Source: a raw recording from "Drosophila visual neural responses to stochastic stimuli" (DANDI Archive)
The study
The authors alter ion channel expression in single cell types of the fly motion-detection circuit and ask how the timing of excitatory and inhibitory inputs relates to speed tuning. T4 (light edges) and T5 (dark edges) are direction-selective cells that compare signals from neighbouring points in space.

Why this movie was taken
It is one of many recordings collected to compare T4/T5 responses between manipulated and control flies; it was not chosen for what it shows. By its label (T4T5_GC6f_Slo_IsolatedBars) this is a genetic control: a female carrying a slo overexpression transgene with no target cell type. T4 and T5 in the optic lobe of the living fly express GCaMP6f (brighter when calcium rises), imaged by two-photon at 930 nm. Left: fluorescence, fixed contrast. Right: dF/F against each pixel's 25th percentile in the clip, -45.2% (black) to +413.6% (white). The clip is the first 780 of 12762 raw frames, 4 averaged per frame: 195 frames over 0-59.69 s, about 0.31 s apart, assuming 13 Hz (the series header says 3 Hz, taken as an error). The session included isolated bars, but stimuli and their times in this clip are not stored. Scale and orientation unknown. Frames appear already motion-corrected, which can leave black margins and jumps; bleaching is uncorrected. Horizontal stripes or uniform flicker are probably stray stimulus light.

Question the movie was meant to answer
Does calcium in T4 and T5 neurons of this control fly change during the session, and if so where and when?

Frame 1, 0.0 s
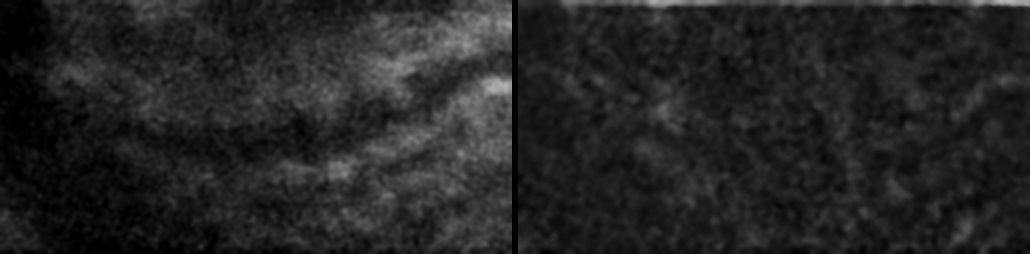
T4 and T5 are the first direction-selective neurons in the fly's motion pathway. From other work, T4 dendrites in the medulla and T5 dendrites in the lobula each combine excitatory and inhibitory inputs from neighbouring points in space whose timings differ, so an edge moving the preferred way depolarizes the cell and opens voltage-gated calcium channels. Their axons end in four lobula plate layers, one per cardinal direction. GCaMP6f reports that calcium entry, with a lag of some tenths of a second. Isolated bars probe how each local input contributes. Slo is a calcium-activated potassium channel that could shorten responses, but here the transgene has no target cell type, so the circuit should behave normally.

The labelled arbors form curved, fibrous bands of neuropil separated by a dim, poorly labelled strip. These are probably stacked lobula plate layers of axon terminals, though anatomy alone cannot confirm this or separate T4 from T5. The neurons now sit close to resting calcium: dF/F is low and grainy nearly everywhere, with only a faint raised patch in the upper band that could be weak activity or noise. The brighter arbors in raw fluorescence therefore mostly reflect denser processes or more indicator, not stronger firing; the bright top rim is a motion-correction margin.

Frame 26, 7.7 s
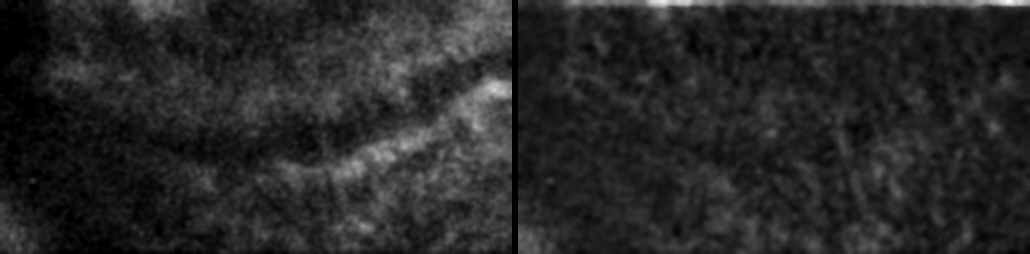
T4 and T5 stay near resting calcium through these eight seconds, with no layer-specific response. All the labelled bands brighten together by roughly a tenth around 0.6 s and settle by 1.5 s; so weak and uniform a rise could be a broad response to the start of the session or an imaging transient, and cannot be assigned to particular cells. The faint patch in the upper band has gone by 1.2 s and does not return, so it was more likely noise or a very brief local event than sustained activity.

The one local candidate for real signal is the dense tip of the lower band beside the dim strip: its terminals are weakly raised in dF/F in most of the frames from about 1 to 6.5 s, then less so at 7.7 s. That could be a little calcium entering a few terminals. However, the arbors also shift and sharpen slightly, which can move bright processes across pixels, so I would not call it a response.

Thin neurites now show crossing the dim strip, probably axons linking the layers, brought into focus rather than newly active. Quiet terminals fit cells lacking an effective motion stimulus, but without stimulus times this cannot be tested.

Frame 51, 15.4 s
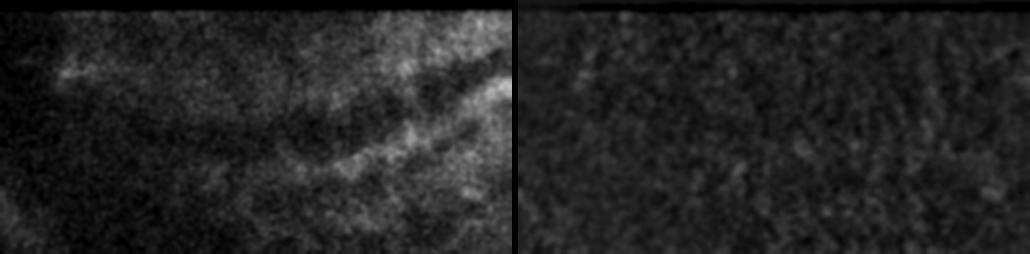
T4/T5 processes now take up calcium at separate places and times, the first convincing activity in the clip, and it begins abruptly at 8.0 s. Fluorescence then rises across both bands within one frame, most on the lower band's edge, where one spot nearly doubles and is down again by 8.6 s. Puncta below the dense tip brighten at 8.0 to 8.3 s, the tip itself at 8.9 to 9.5 s, and a short process on the upper band's edge stays raised to 11.7 s. The tip and puncta largely fade by 10.2 s, while the far end of the upper band flares repeatedly, most strongly at 10.8 s. Neighbouring terminals differ in timing, so a focus shift alone explains this poorly, though the broad onset could include movement or a wide-field input.

A second, orderly response follows in the outer part of the lower band, away from the edge facing the dim strip. Activity starts at the band's deep end at 11.4 to 11.7 s, reaches new terminals closer to the dense end in each frame, and culminates in one very bright group at 12.6 s that is nearly dark by 13.2 s. Each group dims as the next rises. Since neighbouring columns view neighbouring points in space, this fits an object crossing the visual field and driving one direction layer in turn. By 14.2 s both bands are near baseline.

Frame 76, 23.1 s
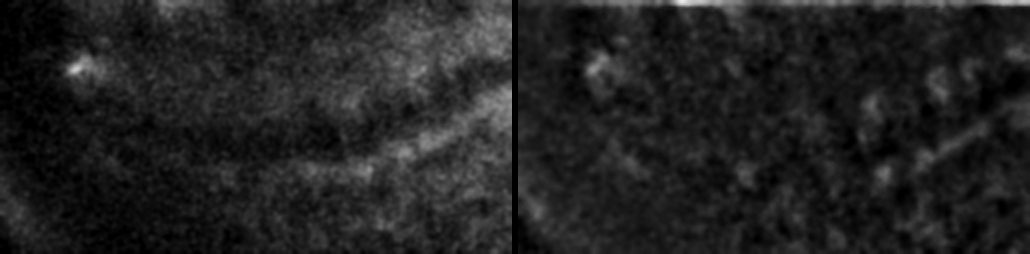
T4/T5 processes return to rest after the orderly response: from 15.4 to 19.1 s dF/F is low and grainy in both bands, so calcium has been cleared and no new input drives the terminals noticeably. At 20.3 s a small process on the upper band's edge, probably the one active near 10 s, brightens for a frame or so. It does so before the tissue visibly shifts, so a little calcium entry is possible.

The best candidate for renewed calcium entry is the far end of the upper band, the same region that was raised near 10 s. A compact cluster there, faint through 21.8 s, is clearly brighter by 23.1 s in both fluorescence and dF/F, while most of the band stays dim. A few neighbouring columns were probably depolarized again, by a bar or spontaneously.

The raised spots that persist after 20.6 s, and the thin line where the lower band meets the dim strip, are less convincing. They stay raised while the tissue is displaced, from about 22 s, and the dense tip of the lower band dims, and they follow the bands' edges, as displaced processes would. The tip's dimming is therefore more likely a change of plane or position than a fall in calcium.

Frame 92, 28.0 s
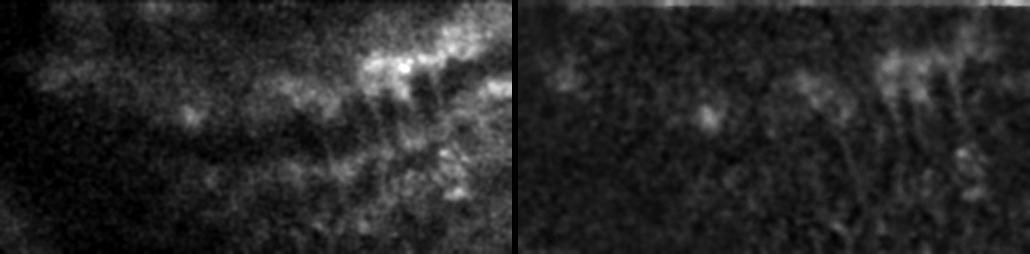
T4/T5 terminals now respond in two episodes, the second the broadest so far. The far-end cluster fades as calcium rises at 23.7 s in a small group deep in the outer part of the lower band. Activity then passes frame by frame to groups closer to the dense end, through 24.0, 24.3 and 24.6 s to 24.9 s, each earlier group already dimming. A separate compact group below the dense tip follows, rising at 25.5 s and peaking at 26.2 s. The path, order and duration of just over a second match the response at 11.4 to 12.6 s, so chance order is unlikely: probably an object crossed neighbouring columns the same way twice, driving the same layer. By 27.1 s both bands are quiet.

From 27.7 s, and clearly by 28.0 s, several groups along the upper band's edge facing the dim strip brighten together, with an isolated cluster farther along and a few lower-band puncta. Confinement to one edge suggests one direction layer. Thin neurites leading from active terminals across the strip also rise in dF/F, so calcium is probably entering axons too, rather than focus alone revealing them.

The dense tip's recovery as the tissue returns near 24.6 s, with the edge-like signals gone by 25.5 s, supports the earlier displacement reading.

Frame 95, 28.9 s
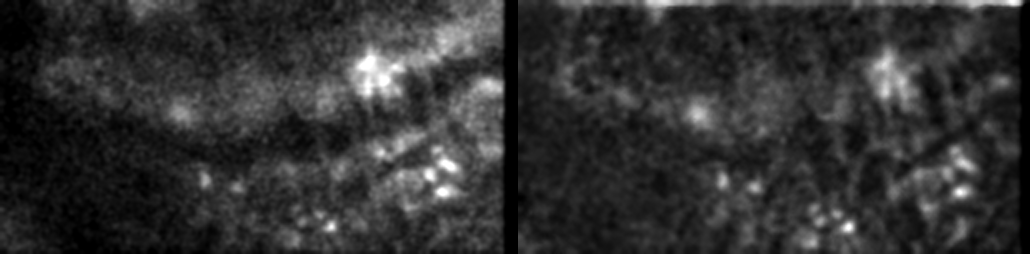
The T4/T5 response now spreads from the upper band into the lower one. Along the upper band's edge, calcium falls in the middle group, while the group nearer the dense end strengthens and narrows to a compact cluster; the isolated cluster peaks at 28.6 s and then eases. Meanwhile, puncta below the lower band's dense tip brighten steadily, a second set deep in that band builds from 28.3 s, and two more puncta stand out by 28.9 s.

These separate sites rise in both fluorescence and dF/F, which suggests calcium entry into individual boutons. The lag of about half a second could mean that layers with different preferred directions, or T4 and T5, are driven at different phases of a stimulus, but this is a guess. The tissue also shifts sideways by 28.6 s, so some puncta may partly have moved into focus.

The thin neurites mostly fade while the dense-end cluster stays bright, which weakens my earlier reading of axonal calcium; focus may explain them.

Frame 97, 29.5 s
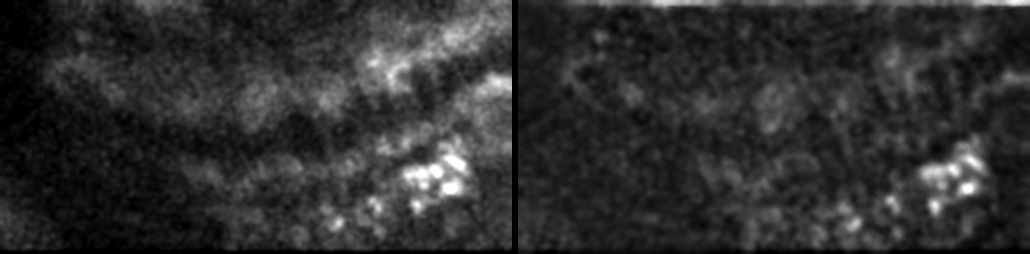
T4/T5 calcium entry now shifts almost entirely to the lower band. In the upper band, both the compact cluster near the dense end and the isolated cluster lose most of their dF/F between 28.9 and 29.2 s. Such a fall suggests input stopped and calcium was cleared quickly; in other neurons GCaMP6f itself decays over a few tenths of a second. A change of plane may add to it, because the tissue shifts again here.

Below the lower band's dense tip, the boutons already active stay bright while others beside them join by 29.2 s, forming a tight group that persists at 29.5 s. New members appearing next to stable ones point to recruitment of neighbouring terminals rather than displacement. The isolated lower-band pair fades, while puncta between the deep set and this group rise by 29.5 s.

This handover supports the two bands being driven at different phases, perhaps by different directions or contrast edges, though that remains a guess.

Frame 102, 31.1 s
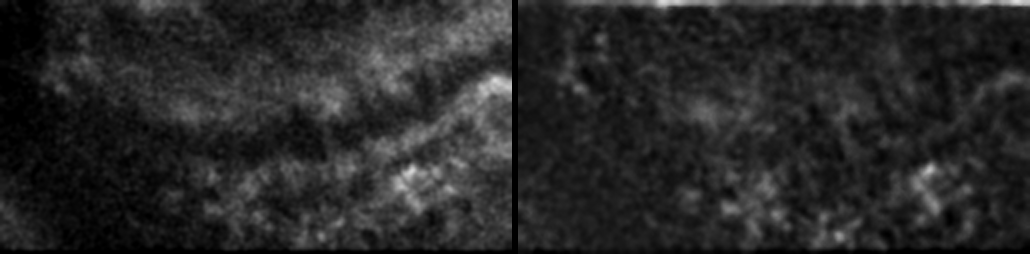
The lower-band T4/T5 response peaks and then ends, with its boutons switching off in turn rather than together. In the group below the dense tip, boutons nearest the dense end lose dF/F from 29.5 to 30.2 s, while those just farther from it brighten to a maximum at 30.2 s. These then collapse by 30.8 s, leaving a weak remnant at 31.1 s. Opposite changes in adjacent boutons argue against focus alone and suggest that input passed from some columns to their neighbours while calcium was being cleared from the first.

Puncta farther along the band peak around 29.8 s and mostly fade by 30.5 s, and a weaker, diffuse set still farther from the dense end rises at 30.5 to 30.8 s. This roughly reverses the order seen near 25 s, perhaps because the stimulus moved the other way, but the early puncta make it no clean sweep and tissue shifts may contribute.

The upper band shows only a brief, small spot at 29.8 to 30.2 s, so it stays largely at rest.

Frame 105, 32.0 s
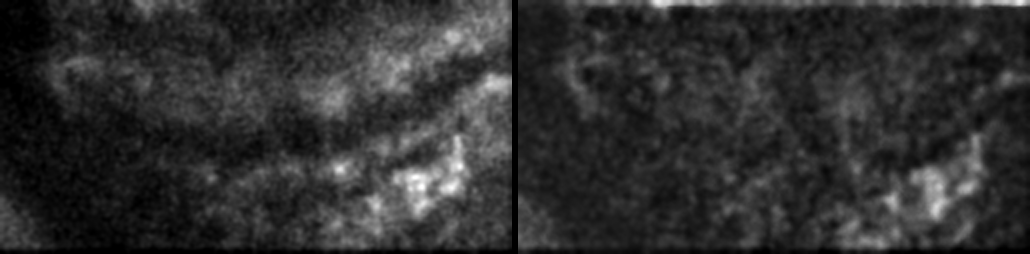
T4/T5 terminals in the lower band are driven again, and activity passes toward the dense end. As the remnant below the dense tip fades, one bouton deep in the band brightens at 31.4 s. By 31.7 s it is still raised while a compact cluster nearer the dense end lights up. By 32.0 s the deep bouton is dark, that cluster has weakened, and a broad group below the dense tip is strongly bright in fluorescence and dF/F, along with a short process extending toward the tip.

This repeats the order seen near 25 s and opposes the looser one just before, so input probably crossed neighbouring columns again, perhaps as a bar passed. The previous response therefore ended in only a brief lull. The broad group overlaps the sites that faded about a second earlier, so the terminals there can be re-driven quickly, though different cells could be involved and the tissue moves slightly.

The upper band stays near rest, which again suggests that the two bands are driven separately.

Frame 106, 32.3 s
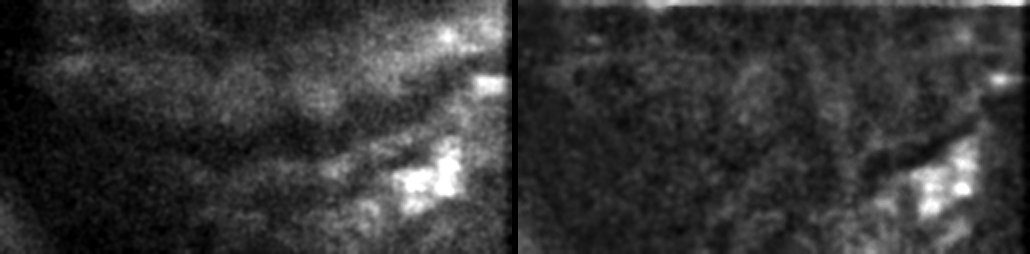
T4/T5 terminals below the lower band's dense tip are still taking up calcium, and the response strengthens rather than moving on. Within about 0.3 s the patchy group becomes a nearly continuous cluster: the two or three strongest boutons approach the top of the dF/F range, and the gaps and the short process between them fill in. More neighbouring boutons are probably being recruited while those already active add calcium faster than they clear it, although part of the rise may be the indicator catching up with calcium that entered earlier.

The dense tip also brightens in fluorescence and dF/F, while weaker puncta deeper in the band dim. This extends the progression toward the dense end, as expected if input were reaching further columns. The dark line along the band's edge marks some displaced processes, but the tissue moves too little to account for the whole rise at the tip. The upper band now joins in at its own dense end, where fluorescence rises by about 40% in this single step while the rest of the band changes less. Both bands are therefore driven at once near the dense end, probably by input to columns viewing the same part of space, and not strictly in turn.

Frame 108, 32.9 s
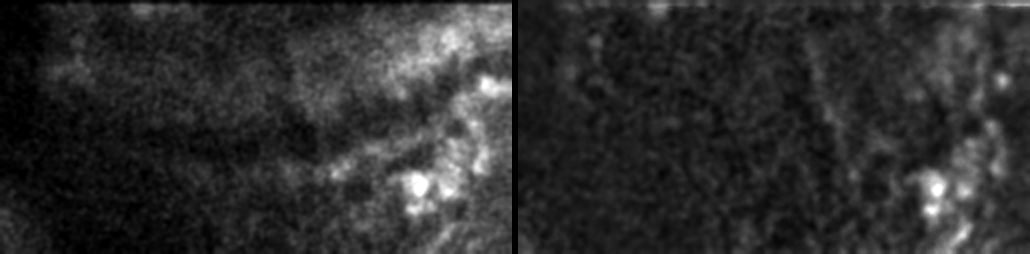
T4/T5 terminals below the lower band's dense tip are past their peak, and calcium now clears unevenly among them. The nearly continuous cluster loses dF/F by 32.6 s, mainly in the boutons nearest the tip and in the previously strongest one, and by 32.9 s it has split into separate boutons. Two boutons on the side farther from the dense end stay bright, one of them stronger at 32.9 s, so they are probably still taking up calcium while their neighbours recover.

A short chain of puncta closer to the dense end appears by 32.9 s in both fluorescence and dF/F, and an elongated process below the cluster stays raised throughout. The chain could extend the progression, but the persistent trailing boutons do not fit a clean sweep. The dense tip's signal changes shape between frames, so movement contributes, yet its overall brightness peaks at 32.6 s and then declines smoothly, which favours real calcium entry there.

The upper band's dense end peaks at 32.6 s too, at about 80% dF/F averaged over the region, and starts to fall by 32.9 s. Its rise is diffuse, as expected if many terminals each take up a little calcium, and it shows that the bands can respond together.

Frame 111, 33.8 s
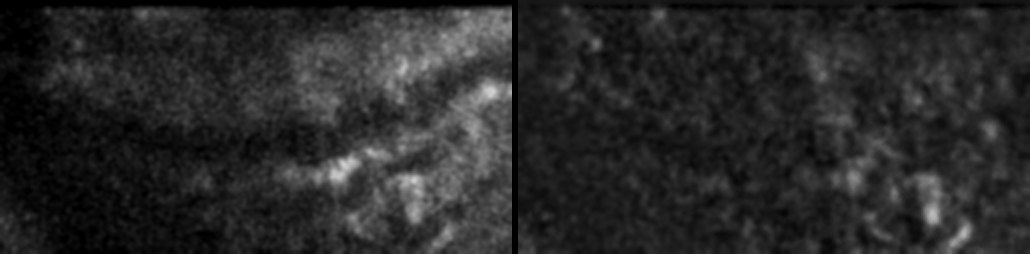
The T4/T5 terminals below the lower band's dense tip now clear most of their calcium, and the response that peaked near 32.3 s winds down without moving on. The boutons nearer the dense end go first: most have dimmed by 33.2 s, and the short chain beyond them is nearly lost by 33.5 s, so any progression that way was brief. The two trailing boutons fade more gradually, merging into one weaker patch that is still raised at 33.8 s. This staggered decline fits input ending later in these columns, with slow indicator decay stretching the tail. The elongated process below also stays raised, so its calcium entry is probably prolonged.

At 33.8 s, processes deeper along the lower band's edge and a few fine ones beside the fading cluster brighten in fluorescence and dF/F. They could be newly driven, but thin neurites also sharpen then, so a change of focal plane may contribute. The dense tip and the upper band's dense end lose most of their calcium over the same second, so these sites end their response nearly together.

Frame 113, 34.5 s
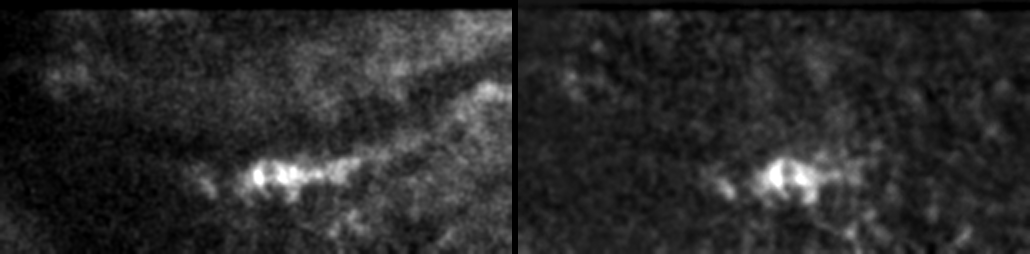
T4/T5 terminals in the lower band respond again, now along its edge facing the dim strip, and calcium entry moves away from the dense end. The weakly raised processes seen there at 33.8 s become a row of very bright boutons by 34.2 s, in both fluorescence and dF/F. By 34.5 s those nearest the dense end have lost most of their signal, while the strongest activity lies deeper along the edge and another small group has risen deeper still. The dense tip barely moves meanwhile, so successive boutons are probably being driven, rather than the tissue carrying one bright set along.

Both the order and the site differ from earlier. The sequences toward the dense end near 12 and 24 s ran through the outer part of the band; this one runs the other way along the edge. Two neighbouring layers with opposite preferred directions would explain that, each answering only when a stimulus moves its way. Other work finds such pairing in the lobula plate, where layer 1 prefers front-to-back and layer 2 back-to-front motion [PMC5582866], though this movie cannot name the layers.

The trailing patch below the tip has cleared by 34.2 s, and a pair of puncta below the row, with an upper-band patch across the strip, rise then fade.

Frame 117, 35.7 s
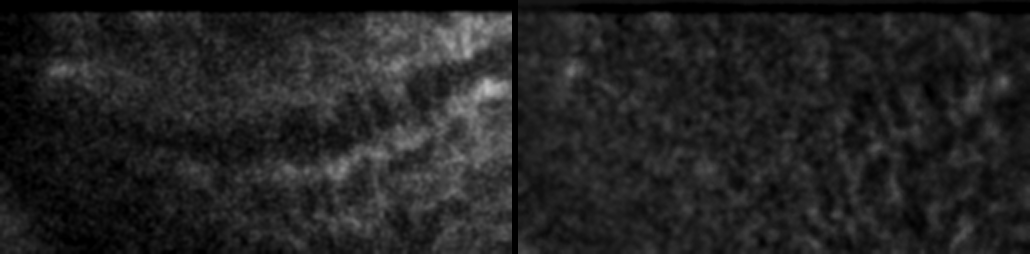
T4/T5 terminals in the lower band carry the calcium wave on to the deepest stretch of the edge, then fall silent. By 34.8 s the small group that had just risen reaches the top of the dF/F range, while the previously strongest cluster shrinks to its deepest bouton. By 35.1 s activity extends still deeper, as an elongated run of processes along the same edge, already weaker. A faint trace remains at 35.4 s and almost none at 35.7 s.

The wave has thus kept one order for over a second along one thin edge. This strengthens the case for a stimulus crossing neighbouring columns and driving one direction layer, though its timing is still unknown. The deep processes almost vanish from fluorescence at rest, so they carry little resting signal and their dF/F may exaggerate calcium entry relative to the dense end.

Clearance within about 0.6 s suggests input ended promptly; tissue movement at 35.7 s may hide a small remnant. The upper band stays mostly at rest.

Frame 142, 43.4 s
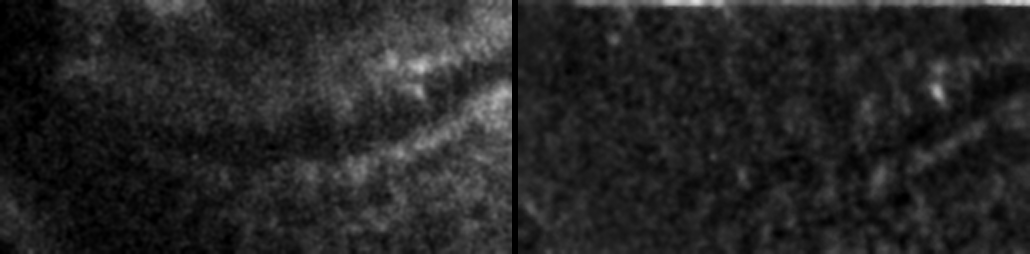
T4 and T5 stay near rest for about six seconds after the wave, then show a small local sign of renewed activity in the upper band. From 36.9 to 40.9 s, dF/F is low and grainy in both bands, so calcium has returned to baseline with no clear further drive. The lower band's dense tip flickers between successive frames from 36.6 to 38.5 s, and the upper band's dense end brightens for a single frame at 37.2 s. Such rapid alternation without a smooth decay fits small movements better than a response.

A small spot where the upper band's edge borders the dim strip begins to rise at about 41.2 s. It has roughly doubled in fluorescence by 43.1 s, and at 43.4 s a neighbouring process on that edge is also bright. The rise begins before the tissue shifts at 42.8 s, and the same site was dimmer when the tissue was similarly displaced near 22 to 24 s, so calcium is probably entering a few terminals or neurites, perhaps as input reaches one or two columns. The thin raised line along the lower band's edge is less convincing: it lies beside a dark line, as displaced processes would.

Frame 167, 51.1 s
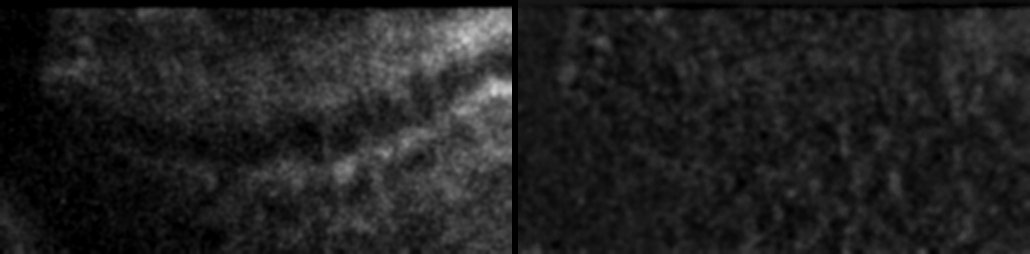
T4/T5 terminals along the lower band's edge carry a second wave of calcium entry away from the dense end, from 46.2 to 47.4 s. At 46.2 s two compact boutons partway along the edge facing the dim strip switch on, one at the top of the dF/F range; both bands had been quieter at 45.8 s. By 46.5 s a brighter row lies just beyond them, at 46.8 and 47.1 s it lies deeper again, and by 47.4 s only a thin run of the deepest processes is left, nearly dark at 48.0 s. Each group dims as the next rises, and the edge keeps its form, so calcium entry explains this better than a focus change. The layer, order and duration repeat the wave near 34 s, some 12 s earlier. Ordered sweeps occur at nearly these two times in several other flies of the study too, so a shared moving stimulus is the likely cause, although its timing is not stored here.

The upper-band spot peaks at 43.7 s, eases, and is nearly gone by 45.8 s, as expected if its input was local and short. A thin neurite leaving the lower band's edge sharpens up to 48.6 s and then fades, more likely a focus change than activity. The thin edge line also disappears by 49.8 s, supporting displacement. By 51.1 s dF/F is low and grainy throughout.

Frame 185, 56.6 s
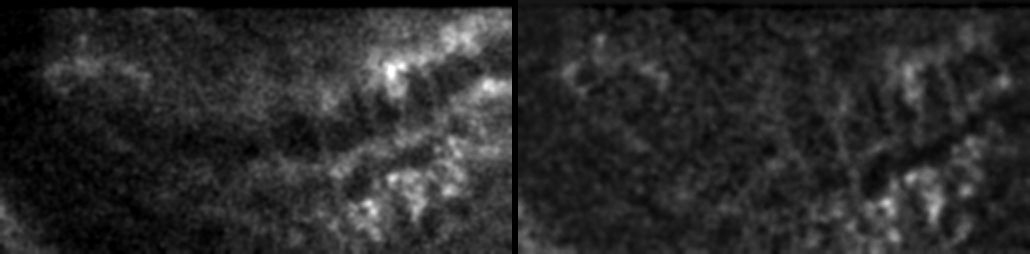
T4/T5 terminals respond in two episodes separated by near rest. From 51.7 s, a group along the upper band's edge and an isolated cluster farther along take up calcium. By 52.9 s activity extends along that edge toward the dense end, with new puncta in the lower band. From 53.5 s a compact set in the outer part of the lower band is brightest, and by 53.8 s the upper band has largely faded. This upper-then-lower order resembles that at 28 to 29.5 s, about 24 s earlier, perhaps because a similar stimulus recurred, but its timing is unknown. Calcium is nearly cleared by 55.7 s.

The second episode starts at 56.0 s with a few puncta deep in the outer part of the lower band. By 56.6 s many boutons below the dense tip rise together in fluorescence and dF/F, with a cluster on the upper band's edge and weaker far-end processes. Both bands are active at once, as at 32.3 s. The main lower-band group lies beyond a dim gap from the edge, which stays weak, so the lower band probably contains two layers, as its opposite sweeps already suggested, although displacement adds a dark dF/F line there. Faint neurites across the strip may be calcium or focus.

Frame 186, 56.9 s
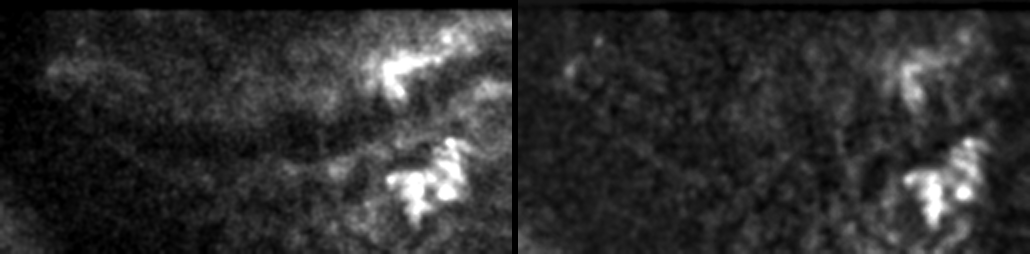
T4/T5 terminals below the lower band's dense tip now take up much more calcium, and the strongest activity moves toward the dense end. Within about 0.3 s, a central cluster and a single compact bouton beside it reach the top of the dF/F range, and the group beyond them rises strongly. The boutons on the side farther from the dense end lose most of their signal at the same site. Rise and fall in near neighbours that hold their positions point to input passing between columns, in the same order as at 32 s, though one step cannot establish a sweep.

The upper-band cluster also strengthens and extends along its edge, so both bands remain co-active, while the far-end processes fade. The dark displacement line has mostly gone, yet the gap and weakly active edge remain, which supports two layers within the lower band. The neurites crossing the strip dim as terminals brighten, so focus probably explains them at least partly.

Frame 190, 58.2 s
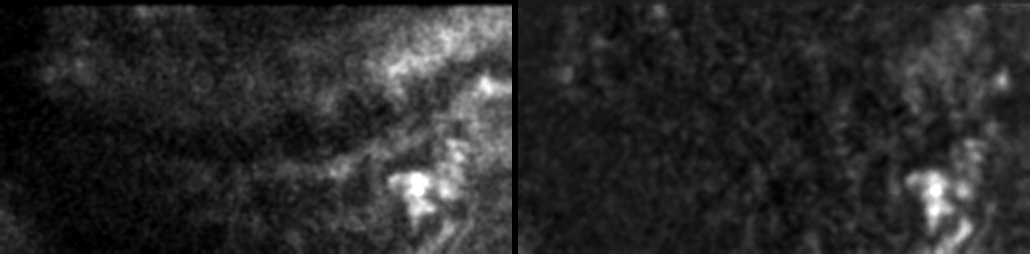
T4/T5 terminals below the lower band's dense tip hold their calcium for about a second and only then begin to lose it, unevenly rather than moving cleanly toward the dense end. The central cluster stays near the top of the dF/F range to 57.8 s and is only moderately weaker by 58.2 s, so its calcium entry is probably prolonged. The neighbouring compact bouton also holds until 57.8 s. The chain closer to the dense end dips at 57.2 s, partly recovers by 57.8 s and then weakens; a sideways tissue shift at 57.2 s may contribute to that dip.

The upper-band cluster stays strongly raised to 57.5 s, spreads toward its dense end, and then falls sharply by 58.2 s to a weaker, diffuse remnant. Both bands are thus co-active for over a second and begin to decline almost together, as if a common input had ended.

A compact spot at the dense tip builds to 57.8 s, then eases. It stays brighter than at 56.9 s after the tissue returns, which favours real calcium entry. An elongated process below the cluster also rises, peaks at 57.8 s and persists. With the lingering cluster, this resembles the response near 33 s, perhaps because similar input recurred, and weakens the sweep reading at 56.9 s.

